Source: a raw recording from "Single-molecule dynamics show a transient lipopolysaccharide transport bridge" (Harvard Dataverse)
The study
The authors label one subunit at a time of the LPS transport machine (LptA, B, C, D or E) in bacteria, inferred to be live Escherichia coli, and film single molecules. These proteins carry LPS from the inner to the outer membrane. Other recordings in the collection change LptC expression or inhibit LpxC.

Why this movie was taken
It is one of many 0.1 s per frame tracking recordings, collected to compare how the subunits move. Cells are untreated; no stimulus is recorded. Yellow to white: fluorescently labelled LptC, the subunit anchored in the inner membrane (tag and dye unknown). Blue: cell bodies from one inverted phase-contrast still taken about 80 s earlier and repeated in every frame, so it cannot show change and may be offset. One panel: 150 consecutive frames, 0 to 15.2 s, the start of a 41 s recording. The crop is 30.7 µm wide, 0.080 µm per pixel, chosen for many spots, lightly smoothed, background-subtracted, with fixed contrast and no bleach or drift correction. TIRF lights only the coverslip side. Spots are diffraction-limited, can vanish by bleaching, blinking or leaving the lit zone, and some may be dye on the glass. "LT16" in the file name is not explained.

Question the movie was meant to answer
How do individual LptC spots behave over time in untreated cells: do they move, stay in place, appear or disappear, and where relative to the cells?

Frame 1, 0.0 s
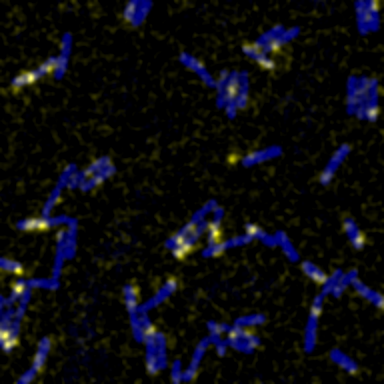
LptC is one link in the machine that moves lipopolysaccharide from the inner membrane, where it is finished, to the outer leaflet of the outer membrane. From other work, the LptB2FG ATPase extracts LPS and pushes it onto LptC, which is held in the inner membrane by a single helix. LptC's periplasmic domain passes LPS to LptA, which bridges to LptD/E in the outer membrane. An LptC that is free, or bound only to LptB2FG, should diffuse in the fluid inner membrane. One joined to a complete bridge should be nearly fixed, because outer membrane proteins barely move. Mobility can therefore hint at assembly state, which the recording will probe in untreated cells.

At the start, labelled LptC is detected as sparse spots mostly on or at the edges of the rod-shaped cells, alone and in small clusters. Some rods carry several, such as the horizontal rod in the close-up with a bright spot beside a broader patch, while neighbours show almost none. The patch could be several molecules or one that moved during exposure. Spots lie at cell ends and along cell bodies, with no single preferred site obvious. One isolated spot just beyond a rod's end may be dye on glass or reflect the offset cell image. One frame cannot separate bridged from diffusing LptC.

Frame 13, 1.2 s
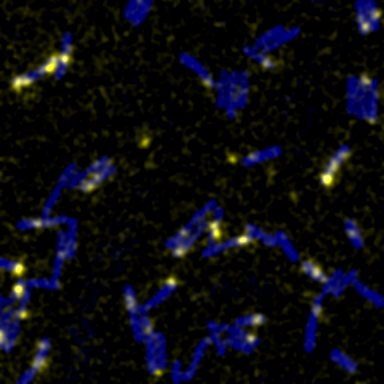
LptC now shows two behaviours: some molecules hold their place while others redistribute within a fraction of a second. Spots stay put, with flickering brightness, at the facing ends of two neighbouring rods near the left edge, and at one pole of the V-shaped pair of rods. That fits LptC tethered through a bridge to the slow outer membrane, though a confined or aggregated molecule would look similar over 1.2 s.

In the isolated rod in the close-up, by contrast, LptC lies toward both ends at 0.2-0.5 s, is brightest at one end at 0.6 s and favours the opposite pole from 0.8 s, peaking there at 1.2 s. LptC there is probably diffusing in the inner membrane, but several molecules blinking or entering the lit zone could mimic this. Other cells change as fast: a very bright focus in the rod near the lower left corner, present from 0.3 s, is largely lost by 1.2 s, while the upper-left rod and the upright neighbour touching it fill with signal at 0.7-1.3 s. The central spot in a nearby cell group fades after 0.4 s.

The isolated spot beyond a rod's end never moves, and signal elsewhere matches the cells well, so dye on glass is now likelier than an offset.

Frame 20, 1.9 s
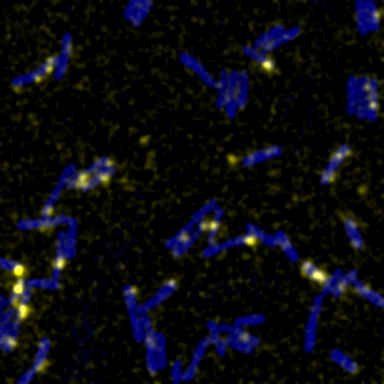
Labelled LptC keeps its two behaviours, and the mobile fraction dominates this interval. In the rod at upper left, both ends are bright at 1.2 s. The outer pole then peaks and fades by 1.7 s while the inner end brightens, and by 1.9 s only weak signal remains along that half. One LptC probably did not cross the cell: the ends are nearly 3 µm apart, whereas membrane proteins of this kind typically diffuse a few tenths of a micrometre in 0.1 s. More likely, separate molecules at each end wander around the rod and out of the lit zone, or blink. In the paired rods of the close-up, spots likewise rearrange between frames.

The two spots on the facing rod ends at the left edge have held position since the start, which strengthens the case for anchored or confined LptC, though not specifically for a complete bridge. The off-cell spot beside the isolated rod also persists, so stillness alone does not prove assembly.

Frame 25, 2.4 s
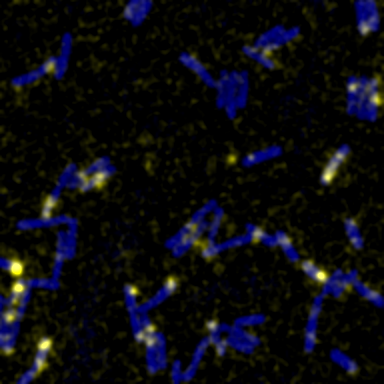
Labelled LptC keeps exchanging along most cells, and the apparently anchored sites now receive visitors. At the left edge, the upper of the two facing rod ends shows a stretched, nearly double spot at 2.2 s that is compact again by 2.4 s, while its partner brightens over 2.1-2.3 s and then dims. Both are over half again as bright as at the start, yet their peaks stay within about 0.2 µm of where they began. So each site probably holds a slow LptC that is briefly joined by mobile ones, although exchange of the bound molecule at a fixed site would look the same.

Just below them, a bright LptC spot is gone within 0.1-0.2 s. Another, partway along the chain of rods to their right, stays in place until 2.2 s, then disappears, which could be bleaching, blinking or release from a confined state.

In the V-shaped pair, LptC lingers at one pole throughout and at the other from 2.1 s. Polar membrane geometry may contribute, since a diffusing protein has little room to travel there.

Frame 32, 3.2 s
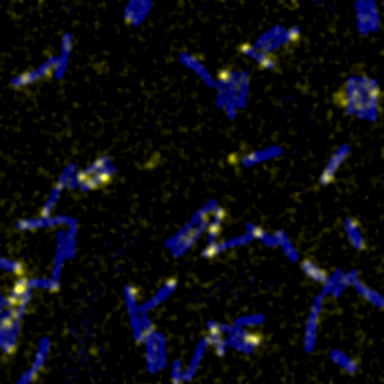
Labelled LptC stays largely mobile, and this interval also shows molecules being lost from view and appearing. In the rod near the lower left corner, the bright polar signal and the weaker signal along the body are both gone between 2.7 and 2.9 s, and the polar focus stays gone. So abrupt a loss fits bleaching or a long blink of one or a few molecules better than gradual spreading.

From 2.9 s, LptC appears at one edge of the central cell block and in the lower cluster, and both spots remain through 3.2 s. Such arrivals probably reflect LptC diffusing round from the unlit side, or dyes leaving a dark state; new synthesis is unlikely this fast.

In the isolated rod at right, LptC signal occupies both halves until 3.0 s, then dims, mostly toward one pole. One pole of the V-shaped pair keeps its spot throughout. The right pole dims to well under half at 2.6-2.7 s and recovers by 2.9 s at exactly the same place, so its LptC probably never left; blinking or a small move in depth would explain the dip. An off-cell patch shifts almost 1 µm between 2.7 and 2.8 s, too far for a membrane protein, so it is probably free label in solution.

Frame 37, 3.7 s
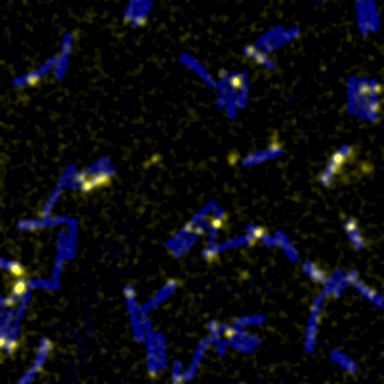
Labelled LptC stays mostly mobile within each cell, but no single path can be followed. In the isolated rod at right, LptC is concentrated at one pole at 3.2 s, spreads along the body by 3.4 s, and at 3.7 s is brightest in the opposite half, almost 2 µm away. That is far for one inner-membrane protein in 0.5 s, so several diffusing molecules, some blinking, are likelier.

The central cell block shows why: its edge spot fades, then coexists with a second inside the block at 3.6 s, before only the second is bright. These are two emitters, not one hopping LptC.

One LptC site on the central rod chain persists throughout, as do both left-edge sites, though the lower is stretched at 3.4-3.6 s. This fits slow or confined LptC, bridged or not.

Two bright off-cell spots last only 0.1-0.2 s, one just beside a block of cells, while a faint patch between cells stays in one area through most of the interval. Label outside cells can therefore be brief or lingering, and some apparent arrivals at cell edges may not be LptC.

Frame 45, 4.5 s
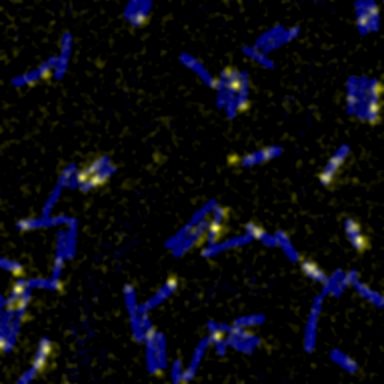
Labelled LptC now shows a clearer contrast between retention and exchange. In the upper central cell block, one bright spot holds its place throughout, fading by 4.5 s, while a second at the block's lower edge is evident from 3.9 s and stays. Both fit LptC bound to a slow partner, perhaps a complete bridge, but confinement or aggregation is not excluded.

In the isolated rod at right, a bright focus dims after 3.8 s; signal then favours one pole at 4.2 s, the opposite half at 4.4 s and the first pole again at 4.5 s. Such alternation probably reflects several mobile LptC molecules moving through the lit zone or blinking, rather than one shuttling back and forth.

The lower-left rod carries strong LptC signal again from about 3.8 s, so its earlier loss was not bleaching of all its label; blinking or re-entry from the unlit side now seems likelier. At the left edge, the upper site is stretched at 3.9 s, resolves into two spots about 0.6 µm apart at 4.0 s, and is left at 4.1 s with a single dimmer one in its original place. A visiting LptC probably moved on while the slow one stayed.

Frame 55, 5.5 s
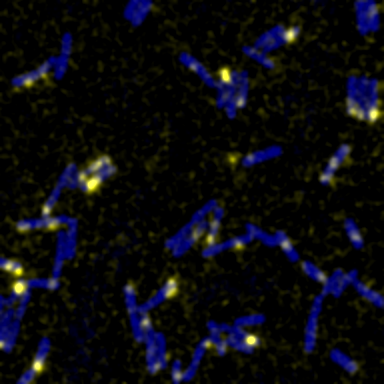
Labelled LptC is now joining molecules that were already settled. In the V-shaped pair, the right pole that has carried LptC since the start brightens from 4.9 s to nearly twice its earlier signal, and by 5.5 s shows two spots about 0.7 µm apart along the rod, one of them at the original place. More LptC probably diffused in beside a resident molecule, though an emitter leaving a dark state could contribute.

In the upper central block, a second spot lights at the block's upper edge at 4.6 s, about 0.9 µm from the one I described as holding its place. Both are visible at 4.6 and 4.9 s, so these are two emitters; the older one is lost by 5.1 s and the newer stays through 5.5 s. The long-lived site on the central rod chain weakens after 5.1 s and is gone by 5.3 s, so its retention was temporary or its dye went dark.

A bright LptC spot stays in the lower cluster at 5.3-5.5 s. The lower left-edge site persists with varying brightness, still the best candidate for anchored LptC, but not proof of a bridge.

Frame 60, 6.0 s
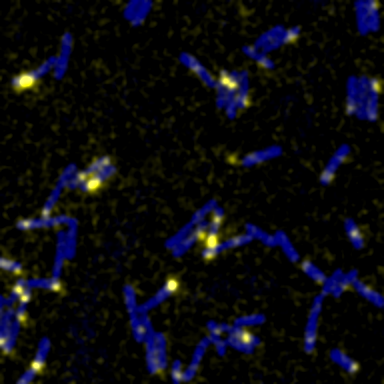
Labelled LptC is becoming concentrated at several sites, by addition to slow molecules as well as by fresh gathering. In the V-shaped pair, the double signal at the right pole tightens by 5.8 s into one compact, still nearly doubled spot that stays through 6.0 s. The arriving LptC probably slowed close to the resident one, through binding or polar confinement. LptC also builds up and holds beside the central rod chain from 5.8 s, while in the upper-left rod it goes from spread along the body to a bright focus near the outer pole.

In the paired rods of the close-up, the brightest spot vanishes for one frame at 5.6 s and returns at nearly the same place, which suggests blinking, although so many molecules share these rods that a replacement is possible.

The lower left-edge site resolves into two spots by 5.9-6.0 s. One keeps the position held since the start, and the other lies 0.7-0.9 µm away along the rod. The site therefore remains a good candidate for anchored LptC, with a second, probably mobile, emitter beside it.

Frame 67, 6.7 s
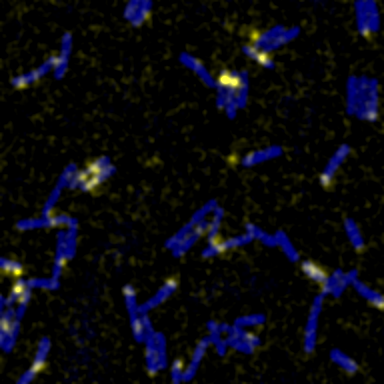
Labelled LptC is now leaving several of the sites where it had gathered, so much of that accumulation was temporary. In the upper-left rod, LptC stays as a bright focus near the outer pole until 6.3 s, when a second focus is already visible about 1.4 µm along the rod; two foci lie closer together along the body at 6.4-6.5 s, and only weak signal remains at 6.6-6.7 s. That spread suggests several LptC molecules left a slow or confined state and diffused away, although a neighbouring emitter coming into view while the focus bleached would look similar.

At the V-shaped pair's right pole, signal drops within 0.1 s at 6.6 s to the level held before 4.9 s, and the spot returns to its earlier position. The visiting LptC left the lit zone or its dye went dark, while the resident one stayed. LptC beside the central rod chain breaks up by 6.1 s.

At the upper edge of the central block, two neighbouring LptC spots are separable at 6.4-6.5 s and persist. They are slow emitters, possibly bridged, though one has been continuously bright only since 4.6 s and the other since 6.0 s.

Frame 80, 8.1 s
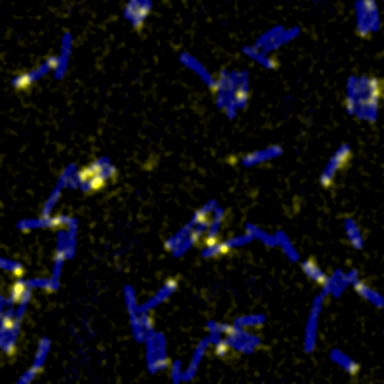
Labelled LptC keeps passing through slow or confined states that last from a few tenths of a second to more than two seconds. In the upper central block, the two neighbouring LptC spots stay bright until 7.0 s, then both fall to weak signal by 7.1 s and one of them is gone by 7.2 s; the longer-lived one had held its place for 2.4 s. A different site at the block's right edge brightens from 7.4 s, flickers and remains at 8.1 s. My suggestion that this pair might be bridged is weakened: joint loss suggests release or exit from the lit zone, though near-simultaneous blinking or bleaching is possible.

In the paired rods of the close-up, LptC forms a compact focus from 6.9 to 7.3 s, then occupies several spots by 8.1 s, so more than one molecule is present. In the lower cluster a new focus appears at 7.2 s and holds its place through 8.1 s.

LptC regathers at the upper-left rod's outer pole at 6.8 s, stretches along the rod at 7.1-7.2 s, is weak by 7.7 s and returns at 7.8 s. Repeated filling suggests polar confinement of exchanging LptC more than one stable anchor. The V-shaped pair's right pole keeps its single spot throughout.

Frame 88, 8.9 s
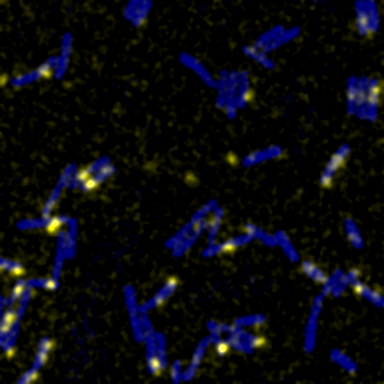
Labelled LptC is again being held at some sites while it redistributes within neighbouring cells. At the junction of rods in the close-up, a moderate focus becomes much brighter at 8.2 s, is seen at 8.4 s to contain two emitters about 0.6 µm apart, and stays through 8.9 s; a smaller focus forms from 8.1 s and holds at the corner of the rod chain below. The focus in the lower cluster also keeps its place and is brightest at 8.6-8.9 s. LptC at these sites has probably slowed after diffusing in, through a partner such as LptB2FG-LptA or through local confinement, but an emitter leaving a dark state would also look like an arrival.

In the paired rods just above, LptC occupies several spots, spreads into weaker signal along the rods by 8.6-8.8 s, then shows two foci toward one end. Several molecules are probably mobile within these membranes.

In the upper-left rod, LptC holds at the outer pole until 8.4 s, briefly splitting in two at 8.2 s, and is mostly lost there at 8.5 s; signal gathers near the inner end by 8.8-8.9 s. The distance is too long to assume one molecule crossed. The left-edge upper site keeps its position through 8.9 s.

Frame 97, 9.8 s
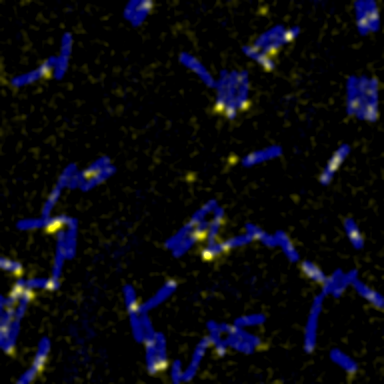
Labelled LptC is switching between slow and mobile states within single cells. In the leftmost rod of the central chain, a focus held mid-rod until 9.0 s is weaker at 9.2 s as signal appears toward the rod's end. Foci at both places, about 1.5 µm apart, coexist at 9.4 s, and the end focus dominates through 9.8 s. The overlap means at least two emitters: probably one LptC was confined at the pole while the other left or went dark. Two off-cell spots stay fixed meanwhile, so stage drift is not the cause.

In the upper central block, LptC signal passes from the right edge to the top, then to two sites at the lower edge, too scattered for one path. The nearby upper-right group gains several foci from 9.4 s, probably LptC diffusing in from unlit membrane. In the lower cluster the long-held focus weakens in place from 9.3 s.

The rod-junction focus has now stayed bright for 1.6 s, and two spots about 0.5 µm apart can be separated in it at 9.2 and 9.8 s. At least two slow LptC molecules probably share the site, in one cell or in the two that meet there.

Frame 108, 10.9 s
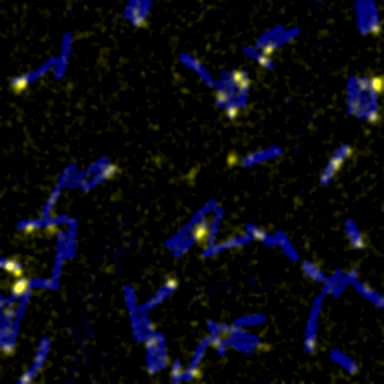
Labelled LptC is being released from some slow sites while it gathers at others. At the rod junction, bright since about 8.2 s, one of the two spots is lost by 10.2 s; the other holds until 10.7 s and then weakens, and separate dimmer spots lie along the horizontal rod at 10.9 s. Some LptC probably resumed diffusing there, so a dwell of about 2.5 s need not mean a permanent bridge. The focus at the corner of the chain below ends abruptly at 10.1 s after nearly 2 s in place, as a single dye going dark or leaving the lit zone would. At the end of the central chain, LptC is nearly gone from its polar site at 10.0 s, shows foci at the end and about 2 µm along the rod at 10.2 s, is mainly mid-rod by 10.5 s, then fades.

In the upper-left rod, foci at the inner end and outer pole coexist at 10.3-10.6 s before the outer one dominates. This is a further filling of the same pole, supporting repeated confinement of exchanging molecules.

In the upper central block, the lowest focus stays while its flanking spots fade and a top focus builds. The right-hand block's upper corner goes from diffuse at 10.7 s to compact by 10.9 s, probably LptC slowing, though label landing from solution could look alike.

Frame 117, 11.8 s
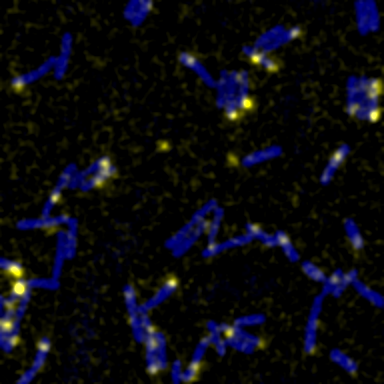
LptC keeps passing in and out of slow states, and different sites in the same group of cells do so independently. Beside the central rod chain, a compact LptC focus holds until 11.0 s, then becomes a weak streak by 11.2 s. A focus forms at the adjoining rod end, about 1 µm away, by 11.4 s, stays through 11.6 s and is nearly gone at 11.8 s. One molecule could have diffused there and been briefly confined, but other foci light up along the same rod at 11.2 s, and whether the two sites share a membrane is unclear.

In the paired rods at left, LptC condenses by 11.2 s, then resolves into several foci, so that focus contained multiple molecules. In the upper central block, the lowest focus persists while the top one fades and another appears at the corner from 11.6 s. The lowest is the better candidate for bound LptC, though not necessarily bridged.

The right-hand block's upper-corner focus spreads by 11.8 s, so that slowing was short-lived.

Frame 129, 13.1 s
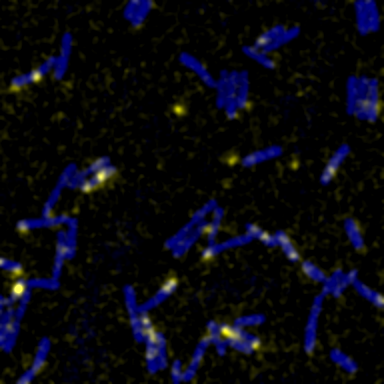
LptC is being lost from sites that held it for a second or more. In the upper central block, the focus at the corner holds steady until 13.0 s and drops within 0.1 s, while the lowest one weakens at 12.1-12.3 s, is bright again at 12.8-12.9 s and is gone by 13.2 s. The lowest, which I called the better candidate for bound LptC, therefore kept its signal for only about 3 s, with a gap. The corner focus both came and went in a single step without spreading, which fits one dye blinking, bleaching or leaving the lit zone better than slow dispersal; release followed by fast diffusion is not excluded. The left-edge and off-cell spots stay bright, arguing against a general focus or illumination change.

In the rod attached to that block, LptC gathers at the outer pole as two close spots by 12.0-12.2 s, merges into one at 12.4 s and has faded by 12.9 s, probably a brief confinement of several molecules. LptC in the upper-left rod settles partway along the body by 12.9-13.1 s, so slowing there is not restricted to the pole. At the V-shaped pair's right pole, a second LptC joins from 12.1 s: the signal is brighter, compact at 12.4 s, then stretched along the rod.

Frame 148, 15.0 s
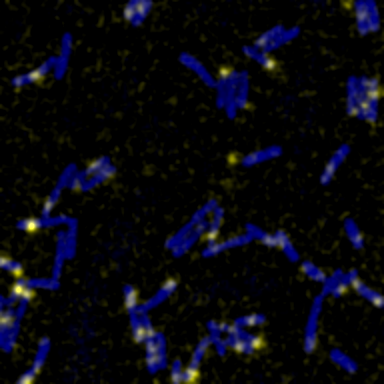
LptC is still cycling between gathered and dispersed states at the end of this stretch. In the isolated rod beside the long-lived off-cell spot, LptC goes from faint to a bright focus near the far end by 13.5 s, weakens from 13.9 s and is gone by 14.7 s, while its off-cell neighbour stays. Brief slowing of mobile LptC is likely, though blinking could contribute. The right-hand block fills with several foci at 14.3-14.5 s, then dims, probably as many molecules pass through its lit membranes.

The V-shaped pair's right pole keeps LptC throughout, with a second spot along the rod at 13.4-13.5 s, as does the lower left-edge site, which splits into two spots by 15.0 s. There the brighter spot is where it has been since the start and the other lies about 0.75 µm away. Long occupancy thus reflects slow LptC that stays put while others come and go beside it; whether a bridge, an aggregate or another partner holds it cannot be told.

One off-cell spot appears at 13.8 s and lasts to 14.7 s, and another stays from 12.9 to about 14.2 s, so label on glass can mimic a dwell of about a second; the new spot just outside the central block's upper edge could be the same.

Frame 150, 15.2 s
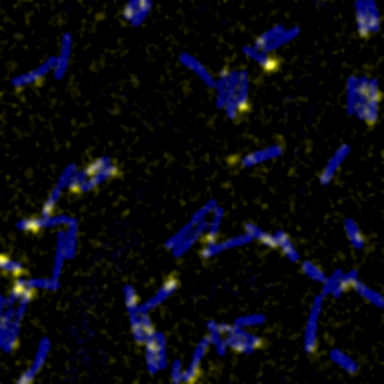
LptC keeps exchanging to the last frame, with mobile and slow molecules side by side. In the horizontal rod, LptC goes from a compact focus at 15.0 s to a short streak along the rod at 15.1-15.2 s, probably as molecules separate or resume diffusing. LptC partway along the upper-left rod fades by 15.1 s, and a focus at one end of the lower cluster dims; neither loss distinguishes release from a dark dye.

In the central block, the upper-edge spot drops and a lower-edge one brightens within 0.1 s. They are about 3 µm apart, so these are separate emitters.

The V-shaped pair's right pole and both left-edge sites remain occupied, within about 0.2 µm of the same place in 90-97% of frames since the start, nearly as steady as the off-cell spot. Over 15 s, most label redistributes within cells and many slow episodes last from tenths of a second to a few seconds, consistent with reversible association or confinement, but LptC at these few sites never leaves. They are the best candidates for LptC held in bridges. Stillness alone does not prove that, since the off-cell spot persists too.

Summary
LptC, anchored in the inner membrane, receives LPS from LptB2FG and passes it to LptA, which bridges to the outer membrane (known from other work; PMC8727689). A bridged LptC should be almost fixed, while a free one should diffuse; a simple single-helix protein in this membrane moves at about 0.4 µm²/s (PMC4276291). From 0 to 15.2 s, labelled LptC in these cells was mostly mobile, with a small fixed minority. Of the on-cell spots, 54% had a spot at the same place (within 0.2 µm) 0.1 s later, but only 20% 1 s later and 12% 10 s later. In a recording of outer-membrane LptE from the same collection the values were 86, 82 and 74%. Some LptC paused: the rod-junction focus, with at least two emitters, was bright from 8.2 to 10.7 s, and one spot in the central block held from 4.6 to 7.0 s. Three sites stayed occupied to the end: both left-edge rod ends and the V-shaped pair's right pole. Mobile LptC joined and left them, but the resident spot kept its place. This fits LptC diffusing between brief binding or confinement episodes, plus a few molecules held much longer, with blinking and bleaching superimposed; average on-cell signal fell by about a fifth.

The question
The movie answers this partly. LptC spots do move, pause, appear and disappear, mostly on cells, both at poles and along bodies. At three sites they stay in place for the whole 15.2 s, within about 0.2 µm in 90-97% of frames, against 4% for a typical on-cell position. At the V-shaped pair's right pole a visitor can be told from the resident: signal nearly doubled at 5.0-6.5 s, two spots were visible at 5.5 s, and the signal fell back in one step at 6.6 s. Foci at two places in one rod at 9.4 s likewise show at least two emitters. Release from a slow state is suggested at 6.3-6.5 s, where a focus gave way to two along the rod, but not proved. The movie does not show which slow LptC is bridged: label is too dense for secure single tracks, many disappearances could be photophysical, and an off-cell spot also stays still from 0 to 15.2 s. Since only one off-cell spot lasted that long in an area several times larger than the cells, dye on the glass is unlikely to explain all three sites.

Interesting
1. A few LptC spots never leave while neighbours exchange around them, and the three bright ones are at rod ends. They could be bridges, aggregates, polar partners or label stuck to cells. Their persistence is fairly certain; the cause is not. Test whether they disappear when LptA docking or LPS synthesis is blocked, and whether they coincide with LptD or LptE.

2. The upper-left rod's outer pole fills and empties repeatedly: at 1.3, 5.6-6.3, 6.8-7.1, 7.8-8.4 and 10.1-11.6 s. This could mean a polar partner or merely motion around a curved cap seen in projection. Recurrence is fairly certain; cause is not. Compare 3D tracks with an unrelated single-helix membrane protein.

3. Many slow episodes last about 0.5-3 s. Some end in one step, as at the central block's corner at 13.0-13.1 s, others with signal spreading along the rod. LptC may bind and leave LptB2FG or LptA repeatedly. Confidence is low to moderate because molecules overlap. Measure dwell times at sparser labelling in LptC mutants that cannot bind LptF or LptA, using fixed cells to measure dye lifetime.

4. Touching cells differ in label: the upright neighbour of the upper-left rod averages about a third of its signal, yet fills brightly at 0.7-1.3 s. It therefore contains labelled LptC that is usually out of view or dark. Distance from the glass, copy number or labelling could differ. Compare whole-cell epifluorescence with TIRF and a constitutive membrane marker.

